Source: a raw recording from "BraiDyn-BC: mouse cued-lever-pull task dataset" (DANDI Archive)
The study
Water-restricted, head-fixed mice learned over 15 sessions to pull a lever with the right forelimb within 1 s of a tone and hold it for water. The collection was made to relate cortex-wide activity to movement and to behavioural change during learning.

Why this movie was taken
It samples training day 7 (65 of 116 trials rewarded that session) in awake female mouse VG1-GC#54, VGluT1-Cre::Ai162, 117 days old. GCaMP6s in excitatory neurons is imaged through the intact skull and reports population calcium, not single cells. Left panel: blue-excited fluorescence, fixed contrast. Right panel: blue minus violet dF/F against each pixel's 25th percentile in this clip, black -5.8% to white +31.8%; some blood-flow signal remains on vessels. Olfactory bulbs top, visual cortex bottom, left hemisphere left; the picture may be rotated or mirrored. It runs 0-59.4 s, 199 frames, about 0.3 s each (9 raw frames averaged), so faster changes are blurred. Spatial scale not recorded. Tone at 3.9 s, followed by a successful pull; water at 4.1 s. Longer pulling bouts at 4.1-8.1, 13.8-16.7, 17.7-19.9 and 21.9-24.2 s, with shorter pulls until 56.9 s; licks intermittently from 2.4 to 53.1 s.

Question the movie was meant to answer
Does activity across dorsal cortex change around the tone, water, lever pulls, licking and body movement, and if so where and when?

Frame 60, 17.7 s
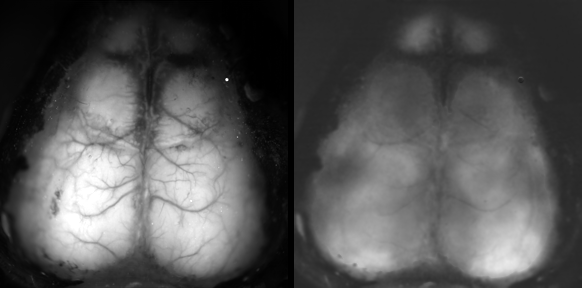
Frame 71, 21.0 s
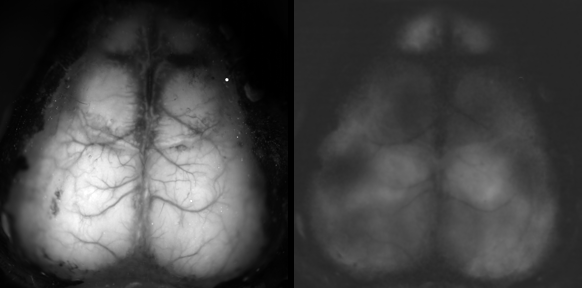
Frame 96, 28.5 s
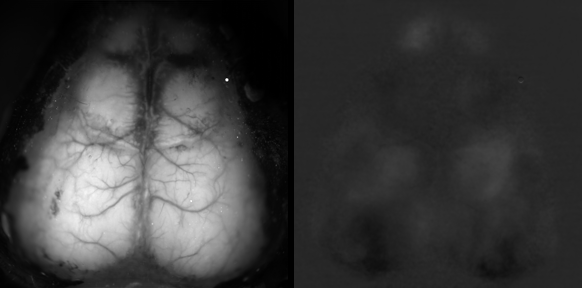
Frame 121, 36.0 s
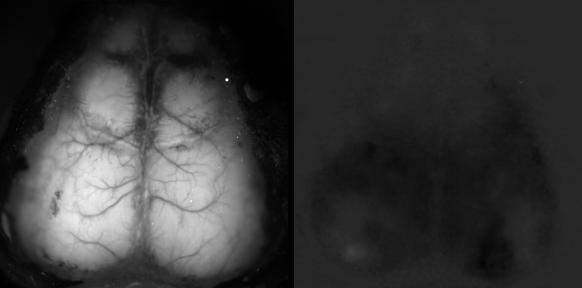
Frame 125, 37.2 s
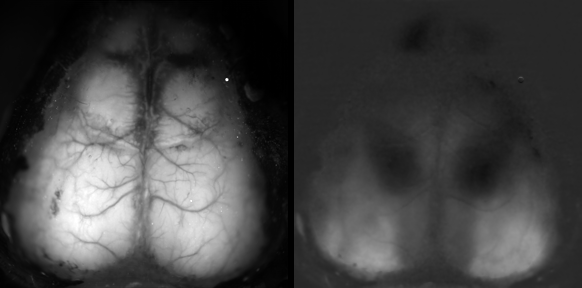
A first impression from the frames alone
A small spot inside each limb patch switches on and off independently of its surround, and the two hemispheres can differ. Seen: a compact left spot stands out above its surroundings at 11.7, 13.5 and 25.2 s. What looks like the same spot is the dim core of a ring at 38.1, 39.9, 50.7, 51.6 and 54.0 s, and the darkest point of the left low island at 52.5 and 55.8 s. The right mirror position can do the opposite: it holds a bright focus at 38.1 s while the left core is dim, and the right focus dominates at 57.6 s as the left one did at 13.5 s. The notes explain the ring as a less engaged body part, but they do not connect it to the earlier isolated bright spot. Established: mouse limb cortex has adjacent forelimb and hindlimb representations. Inference: this may be a separate body-part unit, perhaps hindlimb or paw loading, that each hemisphere gates on its own as posture shifts. The isolated-bright cases fall in the first half and most dim-core cases in the second, so a slow change of posture is possible. Position was matched by eye.

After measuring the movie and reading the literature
A limb-cortex spot sometimes departs from its surroundings
In one mouse, a small fixed spot in the left limb-touch cortex, perhaps the hindlimb area, is sometimes slightly more or less active than its surroundings, but it follows them about 99% of the time, and four of the five reported dim-centred rings are not seen without blood-flow correction.

The decisive tests of body part, paw stimulation and the stored atlas transform, could not be run. The right mirror spot, independent switching and most rings did not hold.

Limb somatosensory cortex is a body map, so parts of one active patch should sometimes separate. The question is whether a spot in the left patch, bright early and dim later, is one such part.

Of the reader's ten left-side cases, five hold clearly in both corrected and blue-only data. The spot exceeds its ring by about 1.5% dF/F at 11.7 and 13.5 s; 25.2 s is weak. It is a dim core within a ring at 38.1 s. At 52.5 and 55.8 s it is the low point, but of a dip that widens steadily to 30 px, so not a compact core. Four of five rings are absent in blue and come from violet subtraction. They may be unmasked or manufactured.

The left position is real. Bright and dark extremes fall within about 9 px, and in blue alone the same mouse has a local peak within 2 px in both other sessions, where about 4% of random positions would do as well. After correction this holds on day 9 but not day 3. Contrast takes both signs at the same surround level, which fixed gain cannot do.

'Independent' is too strong. Core and surround correlate at 0.994, and the private part is about 1% of variance, slow and graded; scattered light contributes to this. The right foci are 12 px apart, lie partly on vessels and do not recur within 6 px in either session. The sides do differ: contrast is uncorrelated here, though correlated at 0.52 on day 3 after correction and only 0.16 in blue. The change between halves is mostly one bright period.

The best reading is a body-part subunit of S1, perhaps hindlimb. A second focus recurs anterolaterally in three of three sessions, the direction of forelimb from hindlimb S1 in published coordinates. It follows lever pulls better than the spot on day 3 but not on days 7 or 9. Identity and cause are untested: the clip has no scale, and the dataset as described has no limb stimulus or hindlimb tracking. The spot's private signal has no consistent relation to lever or coarse load values.

The source passages read do not describe this. The nearest work, LocaNMF, already separates upper- and lower-limb signals by hemisphere, and limb stimulation gives separate foci. What remains is one mouse's small example of somatotopy, and a caution that blood-flow subtraction can draw rings.

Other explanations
1. Blood-flow correction artefact. For: 4 of 5 rings are absent in blue and with regression correction. Against: the bright spot, the 38.1 s ring and the two broad dips are in blue, and the left position recurs in blue in 2 of 2 other sessions. Real masking of blue by blood volume remains possible for the four rings; a lagged violet response was looked for and not seen. About 70% for those four rings; under 10% for the left spot.
2. Uneven expression or gain on a common signal. For: r 0.994, and in the corrected data mean contrast grows with surround level (-0.12 to +0.37). Against: both signs at matched surround level. About 5% as the whole account.
3. Lateral inhibition. For: bilateral dips within active cortex at 52.5 s. Against: the dips are broad and lower drive looks the same; inhibition not measured. About 15% for the dips.
4. Another body part (trunk, digits, hindpaw part). For: position is only roughly placed. Against: the anterolateral neighbour fits forelimb. About 30%.
5. Chance local fluctuation or selection of frames. For: other cortical sites also fluctuate locally; the right spot is only at the 92nd percentile of 374 sites and does not recur. Against: left spot at the 99th percentile and recurrence. About 5% left; about 40% for the right mirror spot.

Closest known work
Nearest: PMC7179949 (LocaNMF, opened by passages). Same: demixes widefield movies into localized components by Allen subregion and hemisphere, and notes that an SVD component merges left lower-limb and right upper-limb cortex that should be separate. Differs: no ring, dim core or body-part gating. Left as new: only this example, a small slow core-surround contrast of either sign.
PMC10097678 (opened): distinct forelimb and hindlimb S1 sites with coordinates in head-fixed mice; imposed forelimb movement.
PMC6814845 (opened): hindlimb and forelimb stimulation each give a primary focus and a response in the other hemisphere; VSD, anaesthetised.
PMC3400596 (opened): paw-specific VSD maps in anaesthetised rats.
PMC8514445 (opened): separate SSp-ul and SSp-ll atlas regions; the basis of the source's registration.

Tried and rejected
- Lever-onset change of the private signal: none on day 7 (left -0.13 ± 0.17, right 0.01 ± 0.14, n=17) or day 9 (left -0.14 ± 0.24, right -0.09 ± 0.26, n=10). Day 3: right 0.26 ± 0.11, left 0.12 ± 0.19 (n=14). The test can detect effects: the day-3 anterolateral focus rises 0.85 ± 0.32.
- Load sensor: raw core r 0.59-0.75, but forelimb foci the same; left private signal -0.25, 0.18, 0.13 (best of several lags, 2 s means).
- Lagged violet after blue as a blood-flow sign: not seen, r peaks at 0.35 at zero lag.
- Display saturation: 0.02% of right-panel pixels at white.
- Blue-only core-ring left/right r: day 7 0.01, day 9 -0.27, day 3 0.16, against corrected -0.10, 0.15, 0.51. Blue alone therefore does not support a clear day-3 coupling; the day-9 blue trace has an outlier of -3.1%.
- Projection, averaging and excerpting: 0.3 s averaging cannot make a fixed spot, though it hides faster switching. Light scatter inflates core-surround r and shrinks the private part. The 25th-percentile baseline of this one clip sets the zero, so 'bright' and 'dim' are relative; it cannot create a sign change over time. Subtracting violet can create rings and probably did in four. The one-minute excerpt cannot establish a drift.

